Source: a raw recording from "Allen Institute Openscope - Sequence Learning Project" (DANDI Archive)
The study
Head-fixed mice on a running wheel passively watch three 2 s greyscale natural movie clips (A, B, C) while a multi-plane two-photon microscope images four visual cortical areas at two depths each. Random-order sessions come before and after training sessions with a fixed A-B-C sequence. The project asks whether cortical neurons come to predict a learned sequence, and whether this is common to several areas.

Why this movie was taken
It is one excerpt of many recordings, not chosen for its content, and may be uneventful. It covers repeats 430-440 of 500 in a training session, 43 min in, with two earlier training sessions on record. Awake male mouse 695164, 143 days old, Cux2-CreERT2;Camk2a-tTA;Ai93(TITL-GCaMP6f); lateromedial visual cortex (LM), 175 µm deep. GCaMP6f in upper-layer excitatory neurons brightens when a cell fires. Left: fluorescence, fixed contrast. Right: dF/F against each pixel's median in this clip, 0% (black) to +35% (white); flickering speckle is noise. Clips run back to back: C is on at 0 s, then A from 0.8 s, B from 2.8 s, C from 4.8 s, repeating about every 6 s. Recorded running speed is 0 throughout. 142 frames, about 0.42 s apart, 59.32 s; each averages 4 raw frames, so fast events are blurred. Motion-corrected, cropped, shrunk and smoothed; 1.21 µm per pixel.

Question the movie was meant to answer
Which cells, if any, change in brightness, when, and is there any consistent relation to clip A, B or C across repeats?

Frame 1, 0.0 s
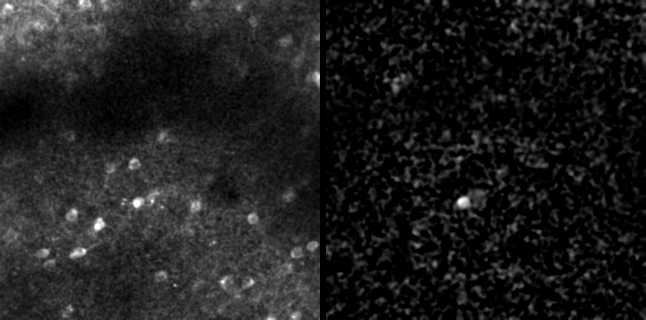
This is layer 2/3 of LM, a higher visual area that receives input from V1. Its excitatory neurons carry GCaMP6f: spikes open voltage-gated calcium channels, calcium binds the sensor, and fluorescence rises quickly, then decays over several hundred milliseconds as calcium is cleared. Several somata appear as rings because the sensor is largely kept out of the nucleus. The haze between them is neuropil, the mesh of dendrites and axons, and the broad dark band is probably the shadow of a surface blood vessel that hides cells there. In other work, upper-layer neurons fire sparsely and favour particular visual features, so a clip-selective cell should brighten at the same phase of each 6 s cycle. Training might also add anticipatory or mismatch activity, though one session cannot isolate learning.

Now, late in clip C with the mouse still, the population is mostly quiet. One compact cell in the central cluster stands well above its own median, so it has probably fired within the last second or so. A fainter patch beside it may be a neighbouring cell or active neuropil, including the cell's own processes. Other bright somata show no clear dF/F, so their brightness probably reflects resting calcium or sensor level. Whether C drove this cell needs later repeats.

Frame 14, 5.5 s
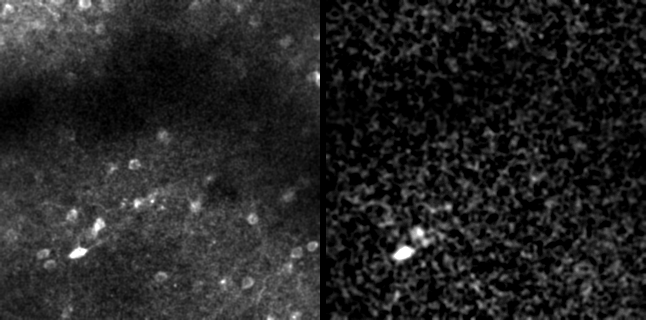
LM fires sparsely through its first full cycle, and different neurons take turns at different clip phases. The central cell's calcium signal is gone by 0.8 s, as expected if a short burst late in C ended and calcium was cleared. A bottom-border source is weakly active 0.5 s into A. A neuron above the vessel shadow then fires strongly 1.3 s into A (about +40%), and a dim soma in the shadow's left edge starts late in A, peaks above +50% as B begins and is quiet 0.4 s later. A cell cut by the top border follows, 0.6-1.0 s into B, and is gone by 4.6 s.

The elongated cell left of the central cluster is silent at 4.6 s but beyond the display limit by 5.0 s, only 0.2 s into C, and stays there now with thin processes lit, so it probably fired a burst. By now the lower soma of the touching pair beside it has joined, and the neuropil across the field is a few percent brighter, as if many inputs were active together. The central cell is still silent, but it was seen later in C. Whether any of these cells follows its clip needs repeats.

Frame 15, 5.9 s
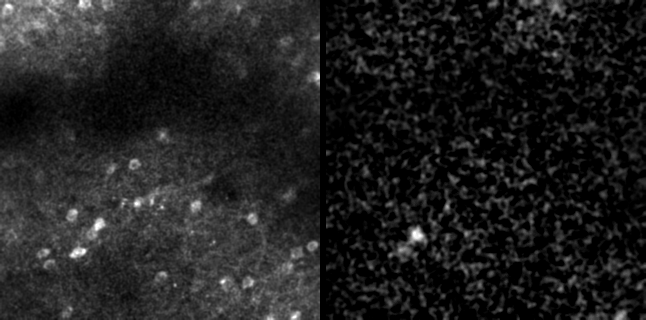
The elongated cell has stopped firing strongly and its calcium is falling quickly, 1.1 s into C. Its soma drops from about +28% to +10% in 0.4 s. That suits GCaMP6f, whose signal halves in about 0.14-0.35 s in mouse visual cortex (PMC4177405), once spiking stops, calcium is pumped out and the sensor unbinds.

Its neighbour does not follow: the signal there stays high (about +25%) and becomes more compact over the dimmer, lower soma of the touching pair. This makes a second cell, firing slightly later or longer, more likely than the first cell's dendrite, which should have dimmed with it. The opposite trends also argue against one common brightness change, and the surrounding resting somata keep their shape and brightness, so a focal shift is unlikely.

The central cell remains silent. Both responses fall early in C, but one repeat cannot show that C drives them.

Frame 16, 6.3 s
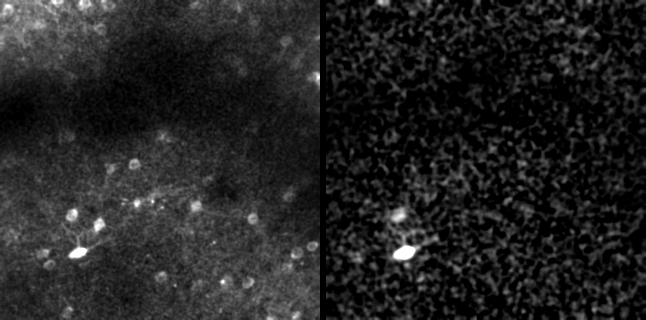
The elongated cell is strongly active again about 1.5 s into C. Its soma goes from a faint patch to well past the display limit within 0.4 s, and thin processes continuous with it brighten in both views. These are probably its proximal dendrites, where back-propagating spikes open calcium channels, so a second burst is the likeliest cause.

The lower soma of the touching pair has meanwhile returned to its median, having been clearly active for two frames, while the soma above the elongated cell brightens by about a fifth and a spot at the top border also stands out. Neighbouring resting somata hold their outline and brightness through these reversals, so separate cells switching on and off explains them better than a shift of the imaging plane.

The elongated cell has therefore been bright twice within this C, with a dip between, which suggests two bursts about a second apart. Whether C drives it still needs the next repeat.

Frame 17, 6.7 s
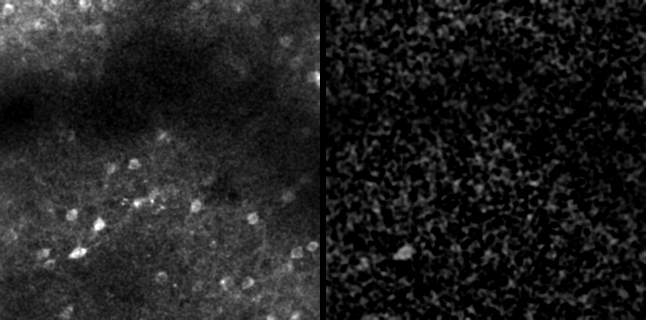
The burst of activity is subsiding as C ends, about 1.9 s into the clip. The elongated cell falls from beyond the display limit to a moderate dF/F (about +16%), and its proximal dendrites lose their clear signal. The soma above it returns to its median. Most likely both cells have stopped firing strongly, with the sensor unbinding as calcium is pumped out; the elongated cell's residual signal fits a larger preceding rise. Their joint dimming does not show that they are connected.

The central cell remains silent. The phase at which it was bright at 0 s, about 1.2 s into C, has now passed without a visible response, so it did not repeat its activity on this presentation. That argues against a reliable C response but not against an intermittent one, since cortical responses commonly vary between trials. The elongated cell still needs the same test.

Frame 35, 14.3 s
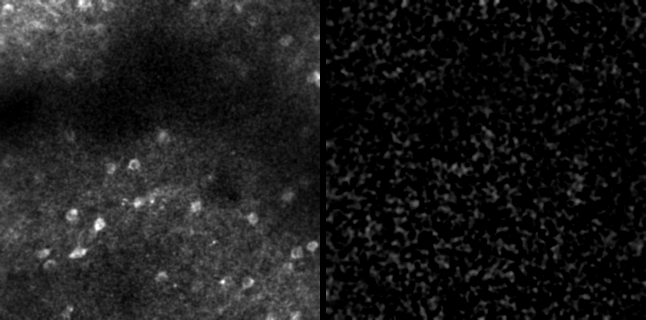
LM keeps firing sparsely across a full A-B-C cycle, and several cells from the last cycle reappear weakly near their earlier phases. A soma near the right edge passes the display limit at 8.0 s, about 1.2 s into A, probably after a burst, and is back at its median by 9.3 s as calcium is cleared. It is silent at this phase of the present A. The soma in the shadow's left edge rises by about 15% just as B starts, as it did one cycle ago. Late in B, a small source below the central cluster brightens just above noise.

The elongated cell rises again 0.6 s into C, but only by about 12%, so any C drive varies in strength. Around 1 s into C a streak at the top-left corner brightens strongly, probably a dendrite or cut-off soma, along with a small spot beside the elongated cell. At 12.2 s, 1.4 s into C, the ring-shaped soma well to the right of the central cluster brightens by nearly a fifth. A compact source near the vessel shadow follows just after A starts.

The central cell is silent again near its original phase, further weakening a C preference.

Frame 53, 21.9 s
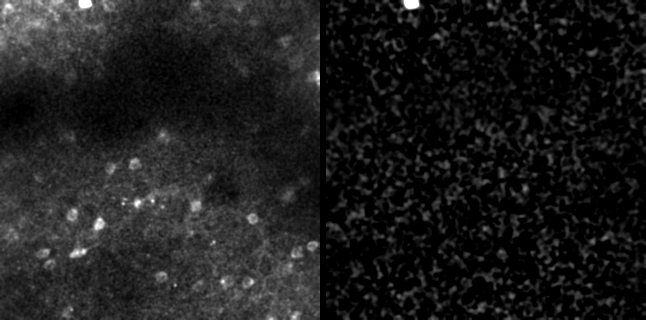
Several neurons now repeat their phase of the cycle. The soma in the shadow's left edge fires at 14.7 s, at the very end of A, reaching about +40%; it was active at this A-B border in both earlier cycles, and rises weakly there again near 21 s. The elongated cell brightens by nearly a fifth at 17.2 s, 0.3 s into C, and is quiet by 18.1 s: its third consecutive early-C response, so drive by C is becoming likely. The small source below the central cluster is weakly active late in B for a second time.

In B, the soma above the elongated cell fires at 16.0 s, 1.1 s into the clip, just after a patch at the left under the vessel shadow brightens with some diffuse neuropil signal.

Now the soma cut off by the top border is beyond the display limit, having risen by 21.5 s, 0.6 s into B. Neighbours do not brighten with it, so a burst is likely. It fired at this phase three cycles ago but not in the two B clips between, so its B response is intermittent.

The central cell stays silent.

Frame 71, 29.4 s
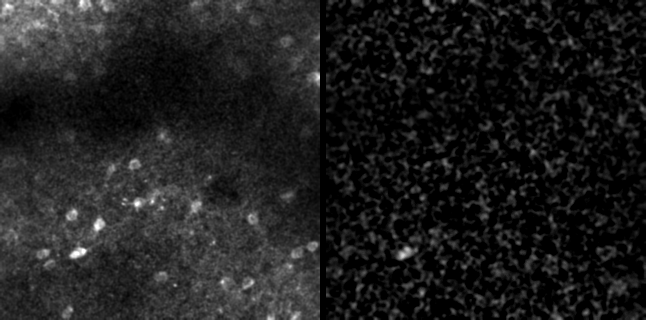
LM stays sparse, and cells return to their phases but skip some cycles. The elongated cell is active again now, about 0.5 s into C, by some 16%. It has thus responded early in four of five C clips, but gave nothing early in the C that began at 22.9 s. A sensory response that fails on some trials would look like this.

In that same C, a small spot in the central cluster and, more weakly, the lower soma of the touching pair brighten at 23.6 s, and the ring-shaped soma to the right shows a small rise 1.1 s in, close to its earlier phase. The soma in the shadow's left edge fires at 24.4 s, late in C, away from its usual A-B border, so its timing is not strict.

The top-border neuron cleared its calcium by 23.1 s and fires again 0.9 s into the next B, at about half its previous size: a third B response near one phase. Late in that B the small source below the central cluster brightens again, with a soma at the shadow's lower right margin.

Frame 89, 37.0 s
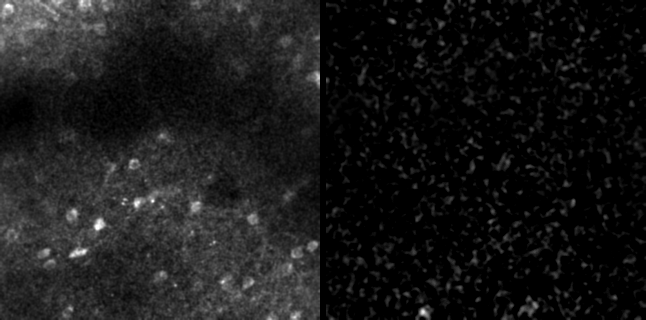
The ring-shaped soma right of the central cluster now dominates C. At 29.9-30.3 s, 1.0-1.4 s into the clip, it exceeds +40%, with faint processes lit, and in the next C it reaches about +60% at 36.2 s, 1.3 s in, falling to baseline within 0.4 s. It has fired near this phase before, so C drive is likely. A bottom-border source fires with it at 29.9 s but not at 36.2 s.

The elongated cell is active earlier in the clip, 0.4 s into C at 35.3 s (about +20%), and quiet 0.4 s later. The two cells thus mark successive moments of C, as neurons tuned to different features of the clip would.

In B, the soma above the elongated cell fires at 33.7-34.1 s, as it did at nearly the same phase three cycles ago. The late-B source below the central cluster returns, with a modest rise in a soma toward the right edge. Neuropil is 2-3% brighter at 34.1 s, probably shared input.

Now, just after A starts, two bottom-border sources appear. The left one was also active 0.2 s into the previous A, so an A-onset response is possible.

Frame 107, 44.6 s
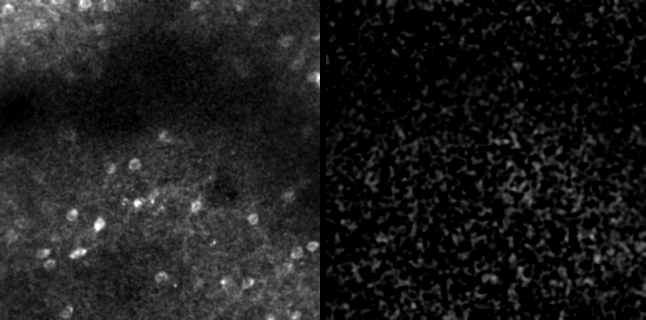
The same two neurons again mark successive moments of C. The elongated cell rises to about +29% at 41.2 s, 0.3 s into the clip, and the ring-shaped soma right of the central cluster reaches +50% at 42.1 s, 1.2 s in, after the elongated cell has gone quiet. The ring-shaped soma is back at baseline 0.4 s later. No neighbour brightens with either, so bursts in single neurons fit best. For the ring-shaped soma this is the third strong response in three C clips, and for the elongated cell also the third in a row.

Other cells keep their phases more weakly: the soma in the shadow's left edge late in A at 38.7 s, the top-border neuron early in B, and the small source below the central cluster late in B. A different top-border soma brightens at 43.3-43.8 s, 0.4-0.9 s into A, and fades. The paired bottom-border sources did not return at this A onset.

Diffuse signal rises about 1% late in A, mainly below the vessel shadow, probably neuropil input. The central cell remains silent.

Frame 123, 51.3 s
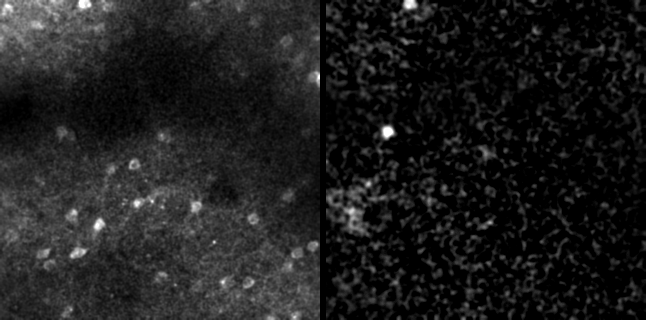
The ring-shaped soma right of the central cluster fires in a fourth consecutive C. At 48.0-48.4 s, 1.1-1.5 s into the clip, it exceeds +60%, and two curved processes continuous with it brighten, probably dendrites filled by calcium as spikes back-propagate. Its signal is small by 48.8 s and gone by 49.2 s. Earlier in the same C the elongated cell shows only a weak rise, near 10%, and the soma near the right edge brightens by about a fifth 0.6 s in.

Late in B, the small source below the central cluster, a soma at the shadow's lower right margin and a source at the left border brighten together. The first two also did so late in B three cycles ago.

The neuron above the shadow fires 1.2 s into A, the phase at which it fired in the first A of the clip. The soma in the shadow's left edge then has its largest response, above +100% exactly as B begins, and is fading now. It has favoured this A-B border, with one exception in late C. The top-border neuron is active again 0.4 s into B. Diffuse signal at the left is probably neuropil.

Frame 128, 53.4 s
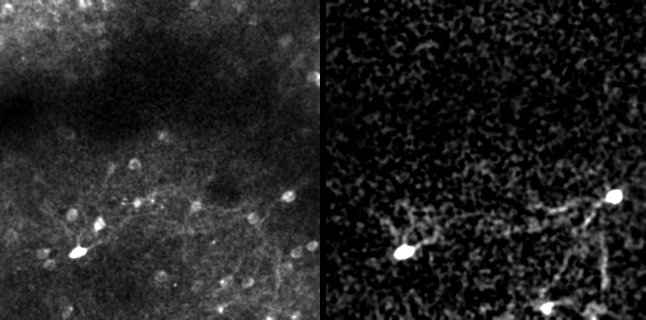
Three separate neurons fire strongly and together early in C, as a brief B response ends. The elongated cell, the soma near the right edge and a source at the bottom border go from near baseline at 53.0 s to beyond the display limit 0.5 s into C. The first two light branching processes, probably dendrites filled by calcium as spikes back-propagate, and the neuropil rises by 4-5%, its largest rise so far. Shared visual drive is plausible, but synchrony does not show that the cells are connected.

The elongated cell has now responded clearly within 0.6 s of C onset in six of the nine C clips sampled at that phase, weakly in two and not in one, so C drive is well supported though its strength varies. The right-edge soma fired more weakly at this phase of the previous C, and the bottom-border source fired in two earlier C clips, about half a second later in the clip.

The top-border neuron was active until late in B and is clear by 53.0 s, its fifth response in nine B clips. The soma in the shadow's left edge faded over about 0.8 s from its B-onset peak, as calcium clearance predicts.

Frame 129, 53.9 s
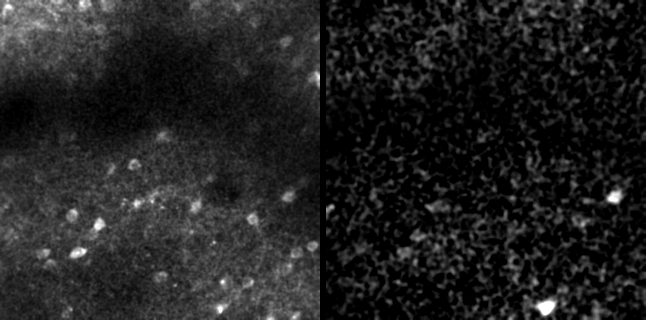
The three early-C responses are now ending at different times. The elongated cell falls from about +34% to +11% roughly 1 s into C, so its burst has probably stopped and its calcium is being cleared. The soma near the right edge also falls by more than half but stays clearly bright. The bottom-border source does the opposite: its fluorescence is still rising, from about +50% to above +70%, so it fired later or longer than the others. A shared onset therefore need not mean a shared firing pattern.

The dendritic signal is lost in nearly all the lit branches. The farther branches keep a quarter or less of their signal, whereas the two fading somata keep about a third or more. Thin processes usually clear calcium faster than somata because they have more membrane per volume, though weaker signals also sink into noise sooner.

The elongated cell dropped just as steeply at this phase of C at 5.9 s, so a brief early-C burst followed by clearance is its usual pattern. The central cell shows no clear response.

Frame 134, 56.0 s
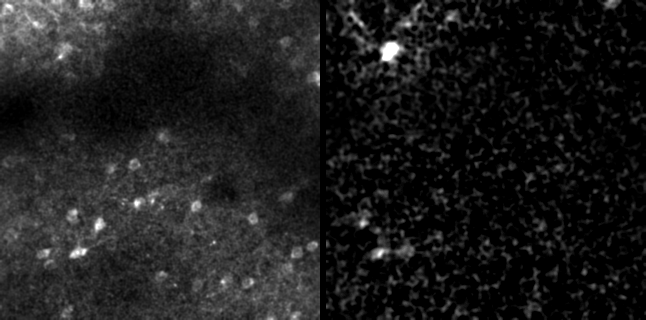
LM's active set turns over within a second as C gives way to A. The ring-shaped soma right of the central cluster fires 1.4 s into C, by about 30%, and is at baseline by 1.8 s. It has now fired in five consecutive C clips, always 1.0-1.5 s in, about a second after the elongated cell, and more weakly in two earlier ones.

The right-edge neuron returns toward its median as C ends, and the bottom-border source clears over about 1.3 s from its peak. A different soma beside that source then peaks 0.2 s into A and fades, so the bottom border holds at least two cells; this second one was also active early in the first A.

Now, 1.1 s into A, the neuron above the vessel shadow is strongly active, and thin processes around it brighten too, probably dendrites invaded by back-propagating spikes. It fired at this phase of A one cycle ago and in the first A, so an A preference is plausible but intermittent. A patch beside the two ring-shaped somata left of the elongated cell also brightens.

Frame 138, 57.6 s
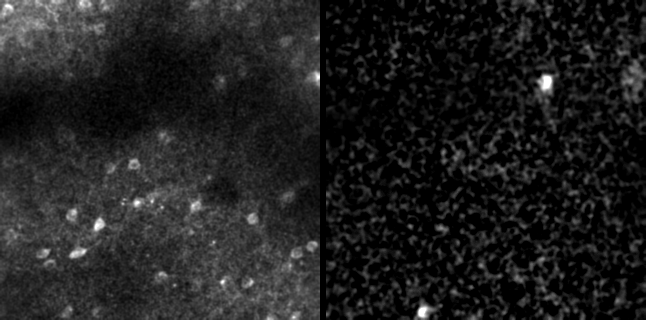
LM's active set turns over again as A gives way to B. The neuron above the vessel shadow reaches its peak, above +90%, at 56.4 s, stays beyond the display limit until A ends, then fades to a faint patch 0.3 s into B and is gone by 0.7 s. Its dendritic branches are already dimming at 56.4 s, while the soma is still brightening, and are dark by 56.8 s. Clearance in thin processes is probably faster, and late spikes may have invaded the branches poorly. This staged decline fits a burst followed by clearance. The patch beside the somata left of the elongated cell faded within 0.4 s. The soma in the shadow's left edge, usually active at this border, is nearly silent this time.

Now, 0.7 s into B, a dim neuron within the shadow fires strongly, probably lighting a thin process below it. A bottom-border soma, faint 0.4 s earlier, also peaks; it was active just after A onset before, so it has no single phase. Their overlap could reflect B drive, but one repeat cannot show it. The top-border neuron shows no clear response, so its B preference stays intermittent.

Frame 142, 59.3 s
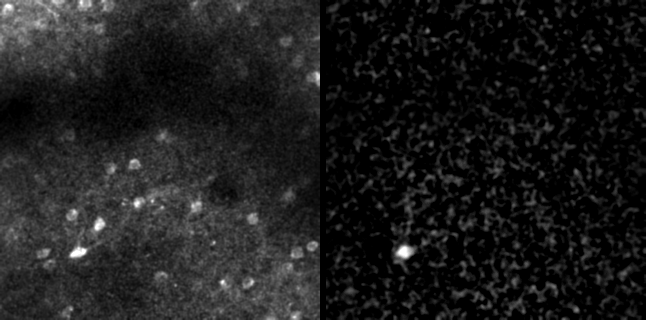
LM's active set changes again as B gives way to C, and the elongated cell fires at its usual moment. It is quiet as C starts and nearly +30% now, 0.4 s in, while no neighbour brightens with it, so a burst in this cell is likeliest. This is its seventh clear response within 0.6 s of C onset among the ten C clips sampled there; two more were weak and one was absent. Its rise just after C onset fits visual drive better than anticipation, and its variable size fits the trial-to-trial variability usual in cortex. The right-edge and bottom-border cells that joined it last time are silent, so that coactivation has not repeated at this phase.

In B, the neuron in the vessel shadow stays bright until 1.2 s, after its process has dimmed, then clears its calcium. A small soma above the central cluster fires alone at 1.6 s, lighting a short process, probably a dendrite, and is nearly at baseline as C begins; it was quiet in earlier B clips, so B does not drive it reliably.

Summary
Upper-layer excitatory neurons in LM fire in sparse, brief bursts. Spikes admit calcium, GCaMP6f brightens, and the signal fades within about a second. The mouse sat still, so running did not cause the changes. Most somata stayed near baseline, but a few fired at fixed moments of the A-B-C cycle. A soma in the shadow's left edge fired as A ended. A top-border neuron often followed within B, and a small source below the central cluster late in B. The elongated cell fired 0.2-0.6 s into C, and the ring-shaped soma right of the central cluster 1.0-1.5 s into C. Responses varied from about 10% to over 100% and were sometimes skipped. Other cells, such as the central one, fired once. At 53.4 s three neurons fired together early in C with dendrites lit. The image stayed in register, with no sign of a focal shift.

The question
Yes. Many cells change, and a few keep a consistent relation to the clips. The elongated cell responded early in C in seven of ten clips (5.0, 17.2, 29.4, 35.3, 41.2, 53.4, 59.3 s), weakly in two and not at 22.9 s. The ring-shaped soma fired in five consecutive C clips (29.9, 36.2, 42.1, 48.0, 54.3 s) and weakly in two earlier ones. The left-edge soma was active at the A-B border in six of ten cycles (2.9, 8.8, 14.7, 21.0, 38.7, 50.9 s), though weakly at 21.0 s, with one burst in late C. The late-B source appeared in six of ten B clips and the top-border neuron in five. The neuron above the shadow fired mid-A in only three. Of 81 active spots, nine were locked to the cycle beyond chance (p<0.005, about 0.4 expected), against none of 24 in this mouse's random-order recording.

The fixed order alone cannot separate a clip from its place. In that random-order recording, four days earlier and with the mouse mostly running, the elongated cell fired in five of seven C clips, after A, B or grey, and in none of the other clips or grey screens. The left-edge soma fired at the end of all eight A clips, whatever came next. Both therefore follow clip content and need no prediction of the next clip. These excerpts cannot show what training changed.

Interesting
First, the timing of a response was steadier than its size. The left-edge soma ranged from about 10% to 110% at one phase. In V1, responses to a repeated movie are episodes stable in time but variable in gain across weeks (PMC8397750); here gain seems to vary within a minute. Arousal is one possible cause. Pupil size and all 500 repeats would test it.

Second, dendritic signal faded before somatic signal near 53.9 s, and near 56.4 s it dimmed while the soma was still brightening. Thin processes may clear calcium faster, or later spikes may invade them poorly, though dim signals reach noise sooner. I am fairly sure of the order, less of the cause. Faster imaging with signal-matched decay fits would test it.

Third, in this mouse's fixed-order recording one day earlier, the elongated and left-edge cells again kept to the cycle but about 1 s later relative to the listed clip onsets. A shared delay suggests a clock offset in one recording more than a biological change, so absolute latencies are less certain than the order of firing. Comparing the screen's photodiode trace with the listed onsets would settle it.

